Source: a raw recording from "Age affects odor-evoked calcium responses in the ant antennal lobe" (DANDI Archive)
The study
The authors image odour responses in the antennal lobe of living clonal raider ants (Ooceraea biroi), about two weeks old (nurse-like) or two months old (forager-like), and ask whether odour coding differs with age. Stimuli are five general odorants, two alarm pheromones or paraffin oil solvent; odours are at 3% or 48%.

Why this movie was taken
It is one of many recordings in that collection, not chosen for what it shows. An 18-day-old worker (clonal line B; ie1-DsRed, ObirOrco-QF2, 15xQUAS-GCaMP6s) gets 48% propionic acid, a general odorant, triggered from 2.4 to 7.4 s (file metadata: 3 s). Two-photon GCaMP6s reports calcium in Orco-positive olfactory sensory axons in the glomeruli. Right lobe; up lateral, right anterior. Top: mean of 4 planes 25-70 µm deep; bottom: 85-130 µm. Left: fluorescence; right: dF/F against the first 3 volumes (dark grey none, brighter a rise, black a fall). 40 volumes, 1.21 s apart, 0-47.18 s; 0.385 µm pixels. Only 8 of 33 planes are used, so some glomeruli are missed. Planes are aligned in x and y only: depth shifts can cause flicker or mottling, and bleaching slow dimming.

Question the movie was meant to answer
Does calcium in the glomeruli change around the propionic acid stimulus, and if so where, when and in which direction?

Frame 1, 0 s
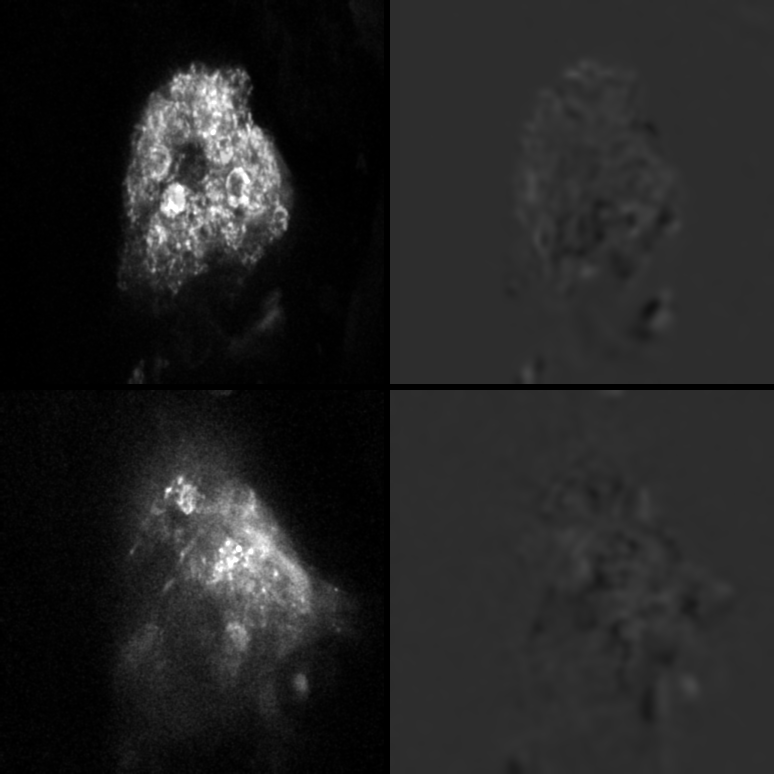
The ant's antennal lobe is at rest before the odour, its olfactory sensory axons holding baseline calcium. These axons run from antennal neurons and end in glomeruli, where they synapse onto projection neurons and local interneurons. In insects generally, neurons sharing a receptor converge on the same glomerulus, so an odour's identity is carried by which glomeruli become active. Orco is the co-receptor that odorant receptors need to form their cation channel; when odour opens it, the neuron spikes, calcium enters the axon terminals through voltage-gated channels, and GCaMP6s brightens.

The superficial planes show a tightly packed mass of glomeruli, several of them outlined as rings, probably because sensory terminals concentrate at the glomerular rim. The deeper planes show fewer distinct glomeruli and a brighter band along the anterolateral edge that may be incoming axons. Unequal resting brightness may reflect axon density or GCaMP level as much as calcium, so bright glomeruli are not necessarily active ones.

The dF/F shows only faint mottling and adjacent light-dark pairs, as expected from slight tissue movement, with no whole glomerulus raised or lowered. Propionic acid, at a high concentration, will test which glomeruli, if any, depart from this baseline.

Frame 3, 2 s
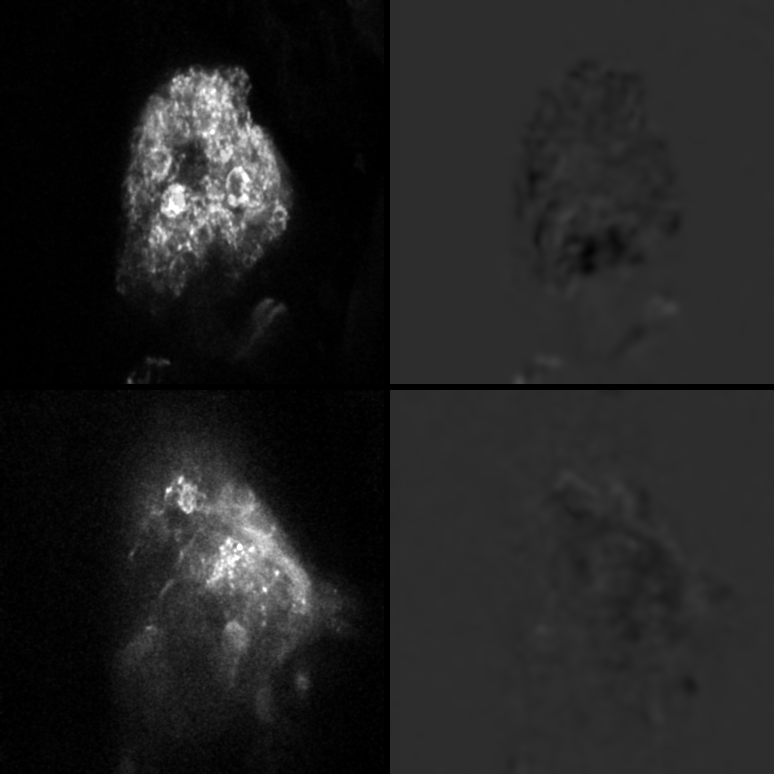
The sensory axons still show no odour response. This volume coincides with the valve trigger, and the vapour must still reach the antenna, open Orco-containing channels and raise terminal calcium enough for slow GCaMP6s to report it.

The one conspicuous change is a patch of glomeruli at the medial margin of the superficial lobe, which brightens slightly at about 1 s and falls below baseline now. Suppressed spontaneous firing could lower terminal calcium, but the swing began before the trigger. The lobe's medial outline also becomes more notched, and structures beyond it change shape, so the tissue has probably shifted in depth, carrying those glomeruli partly out of the sampled planes. All three volumes so far form the baseline, so a rise in one forces a fall in another.

The ring-shaped glomeruli and deeper clusters stay steady. The medial margin is therefore where a later dip would need most caution.

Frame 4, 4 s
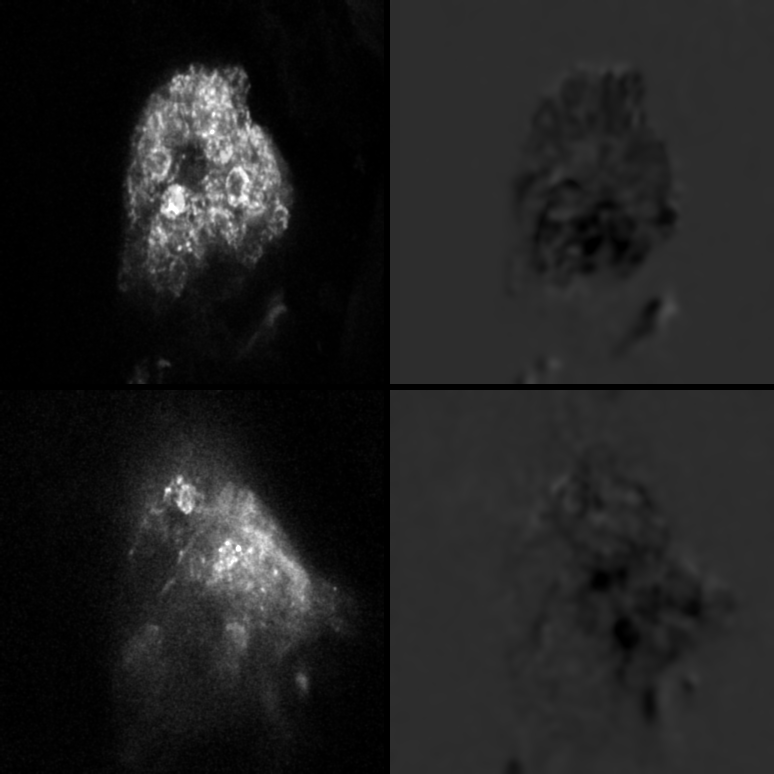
No glomerulus has yet brightened in the planes shown, about 1.2 s after the trigger, so the sensory axons show no clear excitation by propionic acid. Instead, the dip at the medial margin deepens and spreads through much of the medial half of the superficial lobe. Deeper down, new dips appear along the medial side of the central bright cluster, in a rounded body medial to it and near the anterior edge.

Odour could lower terminal calcium by closing tonically active receptors, or through GABAergic local neurons acting presynaptically. Movement explains more of this, though: the superficial dip began before odour could act, the medial notch widens, and a strand outside the lobe shifts, leaving a light-dark pair. The deep anterolateral band also looks more diffuse, and the rounded body has faded and changed outline, as if tissue were sliding through the focal planes. The lobe is probably still moving in depth, possibly masking a small response.

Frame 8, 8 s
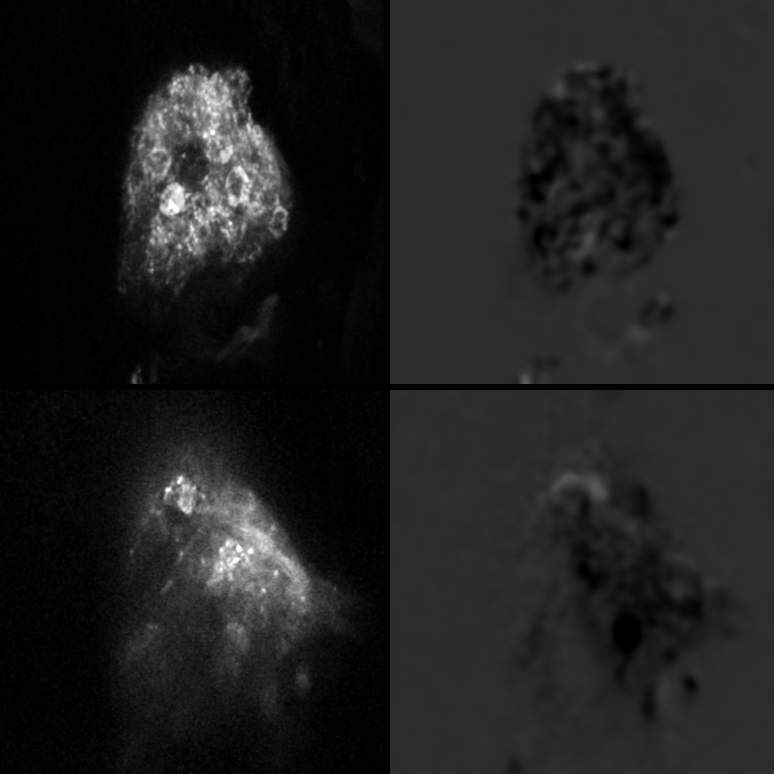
No whole glomerulus in these planes shows clear excitation through the odour period, so propionic acid has not evoked the broad terminal calcium rise expected from strong Orco-channel opening. Instead, the superficial sensory axons dim, by about 11% on average at 8 s. The fall is steady along the anterior margin, where a patch is about 14% down at 5 s and 22% down at 8 s, and so begins after the trigger. Closure of tonically active receptors or presynaptic inhibition could do this, but movement and some bleaching are at least as likely elsewhere, where the dimming is mottled.

The medial dip weakens at 5 s, returns at 6 s and is largely gone by 7-8 s as the notch fills, supporting back-and-forth depth movement over odour suppression there. Deeper, an arc at the lateral rim of the lateral glomerular cluster brightens by nearly 40% at 8 s. Its timing would suit a response, but the cluster as a whole gains only about 3% and its medial side dims slightly, so terminals have probably shifted position.

The rounded body medial to the central deep cluster stays low through these swings, about 30% down at 7-8 s. It is a second candidate for a local calcium fall, though a sustained depth shift remains possible.

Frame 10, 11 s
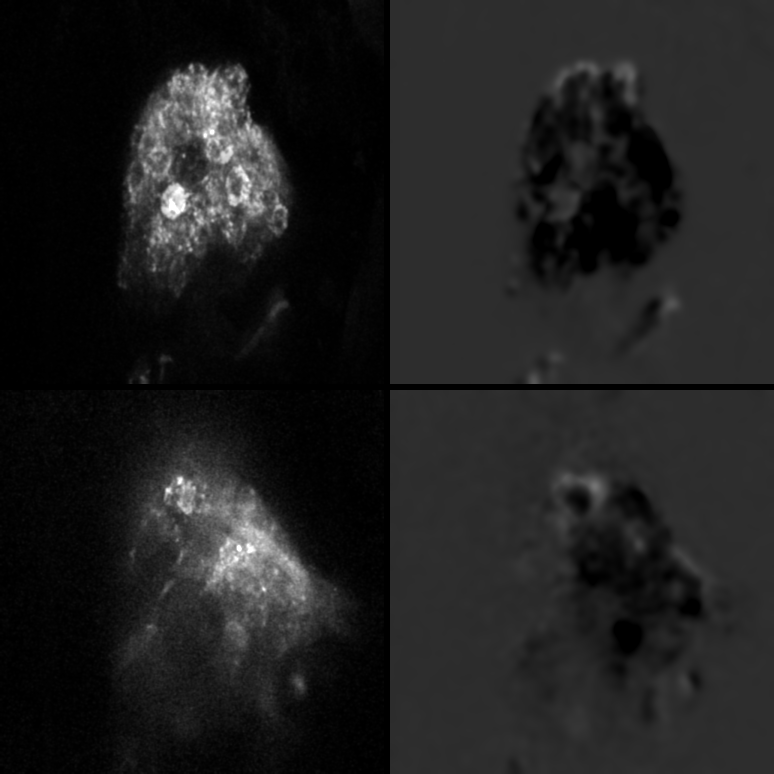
Shortly after the odour valve closes, some sensory terminals along the lateral edge brighten while most of the lobe dims further. By 10-11 s the anterolateral corner is up by about 30%, the lateral and posterolateral rims by about 40%, and the rim of the deep lateral cluster by about 65%. The timing would fit a delayed, slowly reported calcium rise. But the superficial rises are thin strips along the outline, and the bright deep rim borders a darkening core, leaving the cluster's total almost unchanged. Displacement therefore explains them better than excitation.

Elsewhere fluorescence falls, most in the medial half, where the dip builds at 10 s and becomes nearly continuous by 11 s. Lasting presynaptic inhibition could do this, but the medial notch reopens and the strand outside the lobe narrows as the dip returns, so renewed tissue movement probably dominates.

The smooth anterior patch continues its steady fall, now about a third below baseline. Its glomerulus-like outline makes it the better candidate for local suppression, though displacement remains possible. The brightest posterior glomerulus stays near baseline, which argues against uniform bleaching.

Deeper, the rounded body stays low, but the dip around it spreads at 10 s and shrinks at 11 s while the central cluster changes form, weakening the case for suppression confined to that body.

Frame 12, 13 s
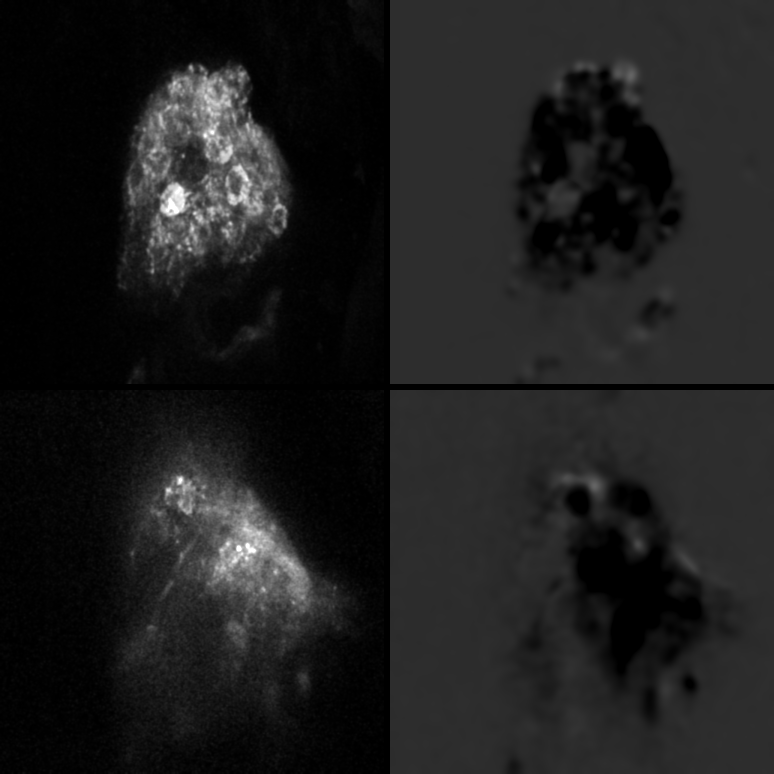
The sensory axons still show no clear whole-glomerulus excitation about 6 s after valve closure; signal is instead lost deeper in the lobe. Between 12 and 13 s the dip spreads quickly around the central deep cluster and merges with that of the rounded body, so this body no longer stands out as a separate site of suppression. Presynaptic inhibition could act this broadly, but the lobe is also moving: the superficial medial dip breaks up as the notch fills, a hollow outlined by deep posterior fibres loses its shape while a thin process sharpens, and the strand outside the lobe becomes curved. A depth shift probably explains most of this.

The deep lateral cluster keeps its bright rim, but its core is now about 30% down and its puncta are rearranged, again favouring displacement over a response confined to the rim. The anterolateral corner stays about a third above baseline.

Superficially, the anterior patch reaches about 40% below baseline and the posterolateral glomeruli dim further. The anterior fall has been smooth while the medial dip came and went, so it remains the better candidate for a local calcium fall, though lasting displacement could mimic one. The brightest posterior glomerulus stays near baseline, without a distinct odour-timed rise.

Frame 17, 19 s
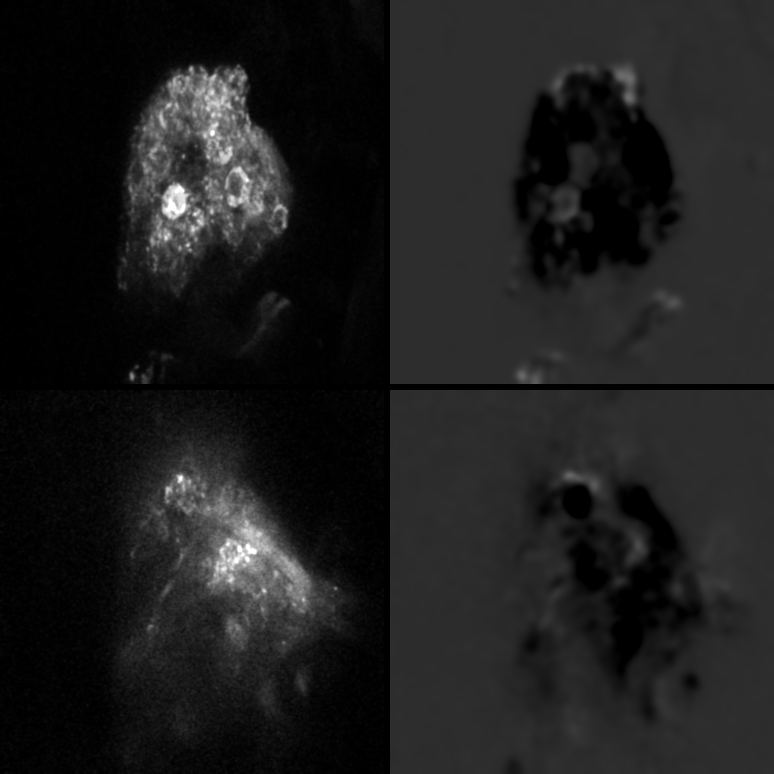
The superficial sensory axons settle at their dimmest, about a quarter below baseline on average, and show no whole-glomerulus excitation about 12 s after valve closure. The deep dip stays wide until 18 s, then shrinks sharply by 19 s as the central cluster resolves into more distinct puncta and a new dip forms along the anterolateral band. The strand outside the lobe fades at 18 s and is back at 19 s. Such abrupt joint changes inside and outside the lobe are better explained by depth movement than by waves of presynaptic inhibition.

The anterior patch levels off nearly half below baseline and does not follow these jumps, so a lasting calcium fall remains possible there, though so does lasting displacement. The rounded deep body also stays low as the dip around it recedes, partly restoring it as a candidate.

The bright rim of the deep lateral cluster fades from its earlier peak while its core falls by about half. The cluster's pattern of puncta no longer matches the one at rest, so different terminals are probably in view, rather than the same ones responding and recovering. The brightest posterior glomerulus gains up to about 10% from 15 s, but it also shifts slightly and looks more ring-like by 19 s, suggesting a different optical section rather than a late response.

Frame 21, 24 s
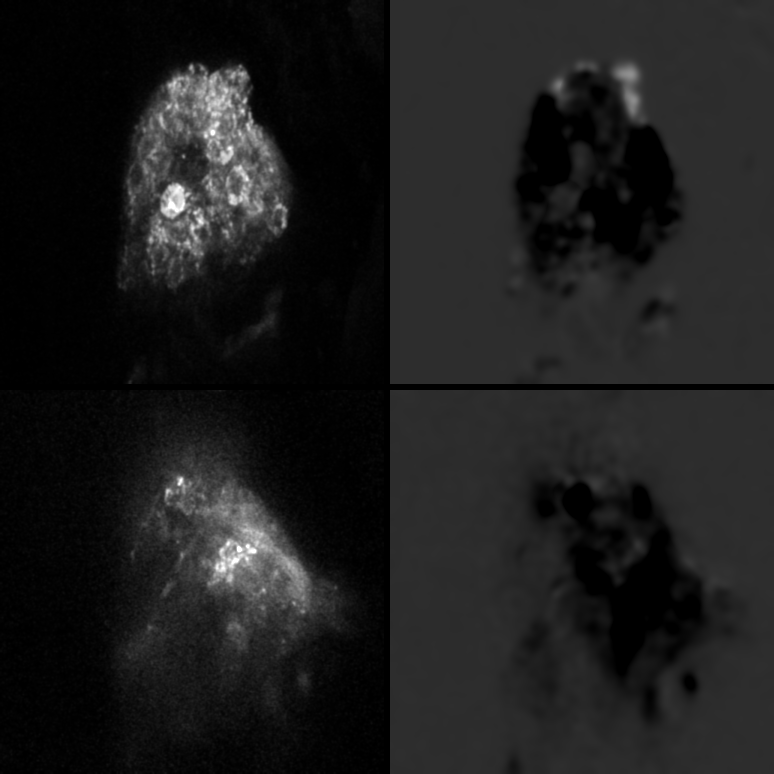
The sensory axons still show no whole-glomerulus excitation timed to the odour about 17 s after valve closure, and the superficial lobe holds its dim state. The brightest posterior glomerulus loses its slight rise and is near or below baseline by 24 s, as a neighbouring oval ring becomes smaller and less complete, so a different optical section explains its earlier rise better than late calcium entry.

The anterolateral corner, bright since about 10 s, roughly doubles its rise to about 60%, and the posterolateral rim reaches 80-95%. The corner also protrudes further as the notch beside it deepens. Such continued growth long after the odour suggests tissue entering the imaged planes, though a late local rise cannot be excluded.

The anterior patch and a similar posterolateral one stay dark with sharp borders, each more than 40% down at 24 s. Lasting inhibition is possible, but little recovery this long after a brief odour favours displacement, perhaps with some bleaching. Deeper, the dip spreads by 21 s, shrinks briefly at 23 s and spreads again by 24 s, reabsorbing the rounded body. The deep tissue is therefore still alternating between sections, which weakens that body's case as a separate site of suppression.

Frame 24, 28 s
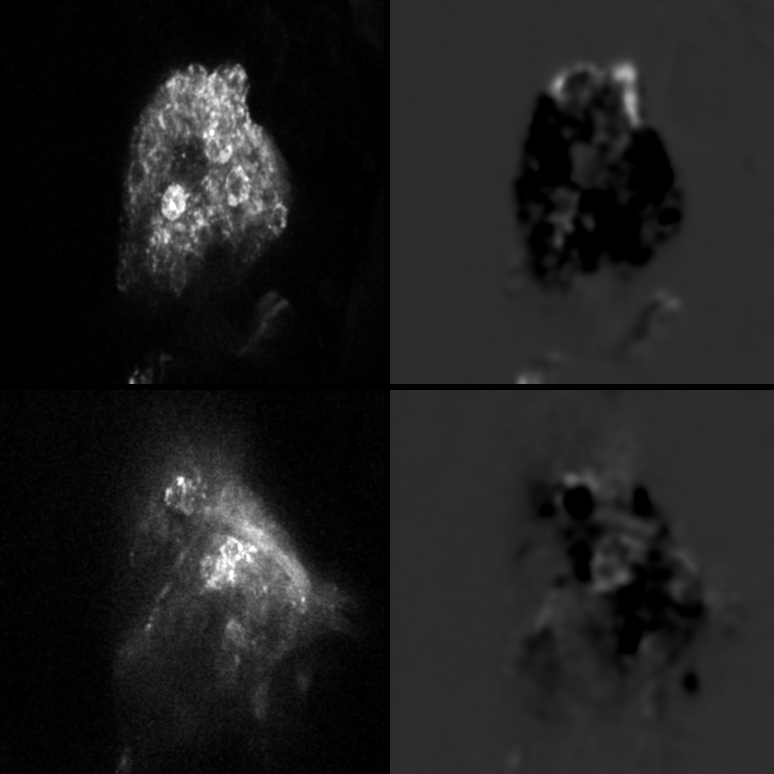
The sensory axons still show no odour-timed excitation about 20 s after valve closure. The deep central cluster does rise above baseline, by roughly 10% on its posterior side, but it flickers: the surrounding dip eases at 25 s, returns at 27 s and shrinks strongly at 28 s. Calcium entry could brighten these terminals, but at 28 s the cluster also looks larger, while the lateral cluster, anterolateral band and a thin posterior fibre all sharpen. That shared change favours tissue moving back through the imaged planes.

As the dip contracts, the rounded body remains low, as it did at 19 s, so local suppression or lasting displacement remains possible there.

Superficially, the medial dip becomes nearly continuous from 25 s as the notch reopens and a process outside the lobe appears, again favouring movement over renewed inhibition. The anterior patch, by contrast, starts to regain signal, from about 43% below baseline at 24 s to about 32% below now; it still looks dark only because the dF/F floor is 25%. Release from inhibition or a returning tissue section could both do this. The posterolateral patch does not recover. The posterolateral rim more than doubles its baseline fluorescence, too late and too edge-bound to be a simple odour response.

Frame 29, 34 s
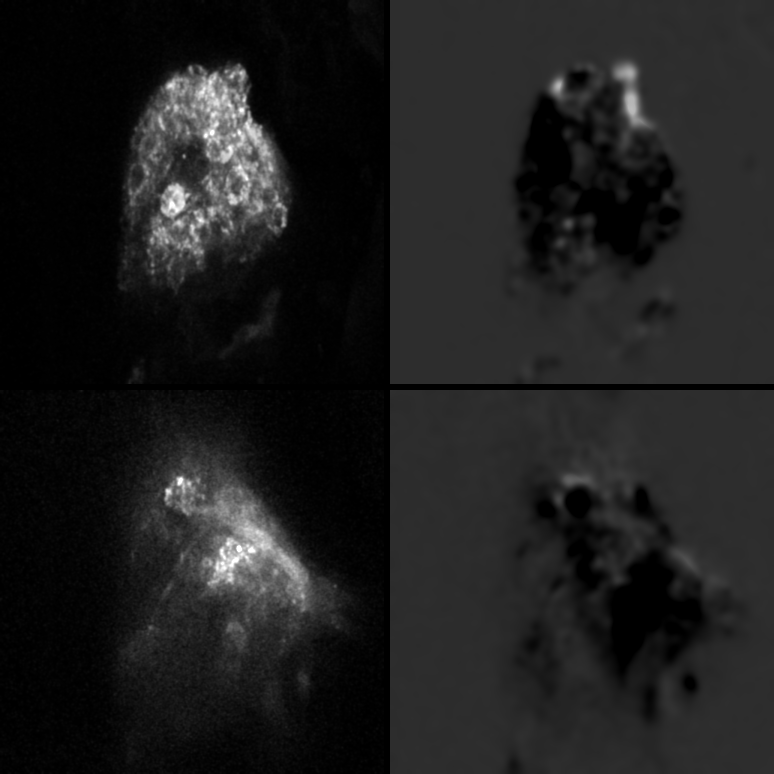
The anterior patch is recovering: its sensory axons regain signal in every volume, from about 28% below baseline at 29 s to about 16% below at 34 s, with no excitation elsewhere timed to the odour. Its uniform dip breaks up along the lateral side from 31 s, as small puncta and a ring-like glomerular outline become clearer there. Slow release from inhibition of the sensory neurons or their terminals could restore calcium gradually. The new texture at the same place means a change of tissue section is at least as likely. The posterolateral patch stays dark, about 44% down.

At 34 s the medial dip eases on its posterior side, while the brightest posterior glomerulus and the oval ring beside it dim and lose definition. The strand outside the lobe changes shape in the same volume, so these opposite changes probably reflect movement rather than opposing calcium signals.

Deeper, the central cluster loses its 28 s rise at 29 s, brightens again at 30 and 33 s, by up to about 20% on its posterior side, and returns to baseline at 34 s as the dip broadens and engulfs the rounded body. These volume-to-volume reversals favour alternating sections over calcium signals and again weaken separate suppression of the rounded body.

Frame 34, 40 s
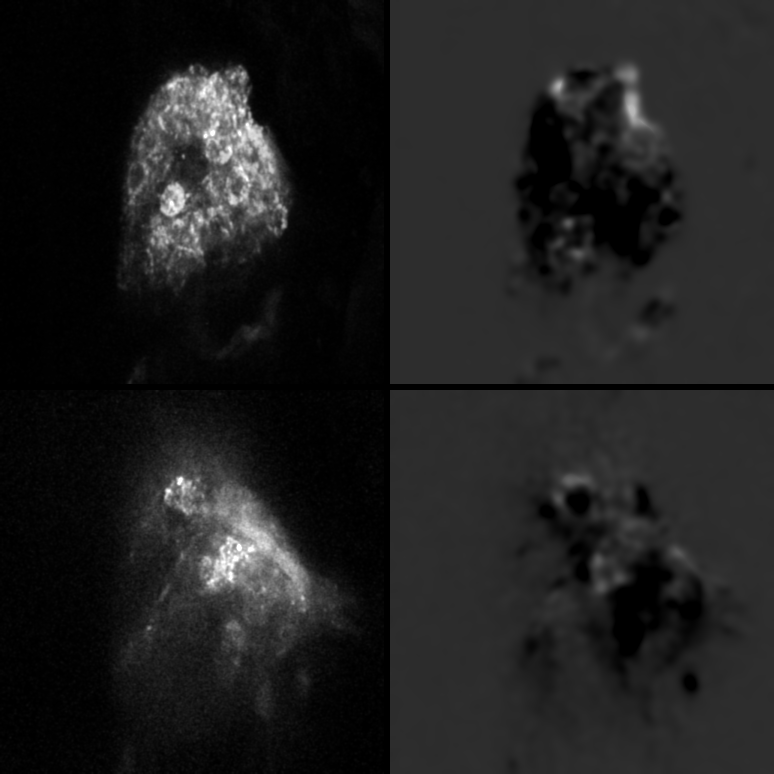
The anterior patch completes its recovery: its sensory axons climb from about 14% below baseline at 35 s to near baseline by 38-40 s, about 30 s after the valve closed. Such a slow return could be calcium recovering from prolonged inhibition, but the puncta there are not arranged as they were at rest, so a changed section may contribute. The posterolateral patch shows no such return, so lasting displacement remains the likelier cause there.

The deep central cluster instead switches between two states. Its posterior part rises slightly above baseline at 35 s, loses the rise at 36 s, regains it at 38 s, loses it at 39 s and brightens again at 40 s. Spontaneous spiking could raise terminal calcium, but at 40 s ring-like puncta and a posterior extension of the cluster appear together, favouring alternating tissue sections. The core of the deep lateral cluster is still dark, although it has regained about half of its earlier loss.

Superficially, the strand outside the lobe straightens from 36 to 39 s and returns to its earlier form at 40 s, when posterior puncta within the medial dip also reappear. These swings do not match the deep ones exactly, perhaps because planes scanned in turn catch different phases of movement.

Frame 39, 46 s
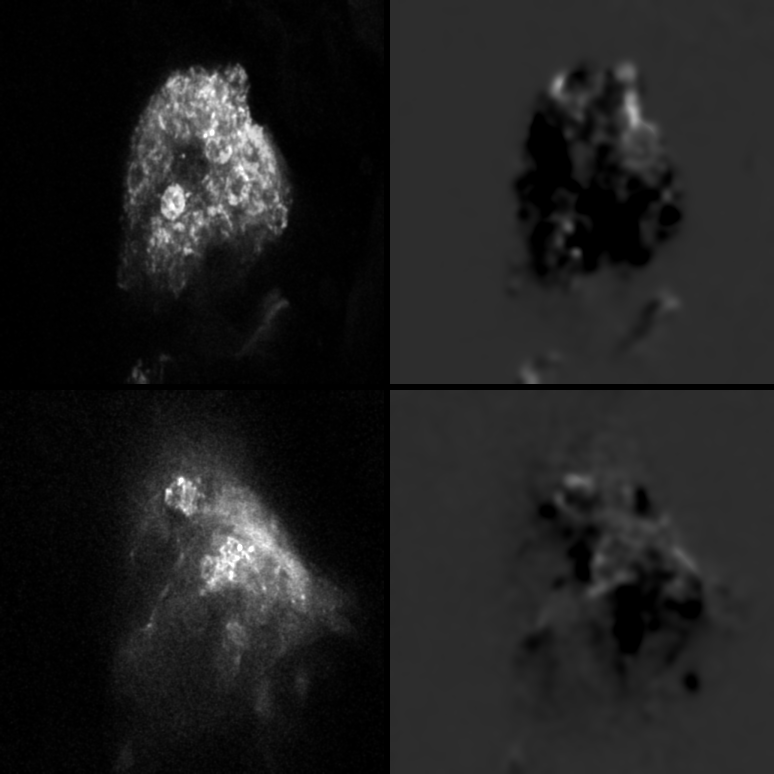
The sensory axons still show no odour-timed excitation about 39 s after valve closure, and the deep tissue keeps alternating between sections. The dip around the central cluster shrinks at 41 s, spreads at 42 and 45 s and shrinks again at 46 s, when the cluster's puncta and a thin posterior fibre sharpen together. The rounded body stays 35-50% down each time, so there local suppression remains hard to exclude.

The dark core of the deep lateral cluster fades further from 44 s, to about 15% below baseline, and the whole cluster is back near its starting brightness. Late release from inhibition could do this, but its puncta also return toward their starting pattern, as expected if the original tissue section comes back into view.

Superficially, the anterior patch stays near baseline. A faint rise follows the rim of an anterolateral glomerulus from 41 s, beside the protruding corner, whose own rise is shrinking. This probably reflects a shifted section, being far too late for odour-driven calcium entry. At 46 s the medial notch reopens and puncta appear beyond the lobe, again tying the medial dip to movement. A weak response could still be hidden.

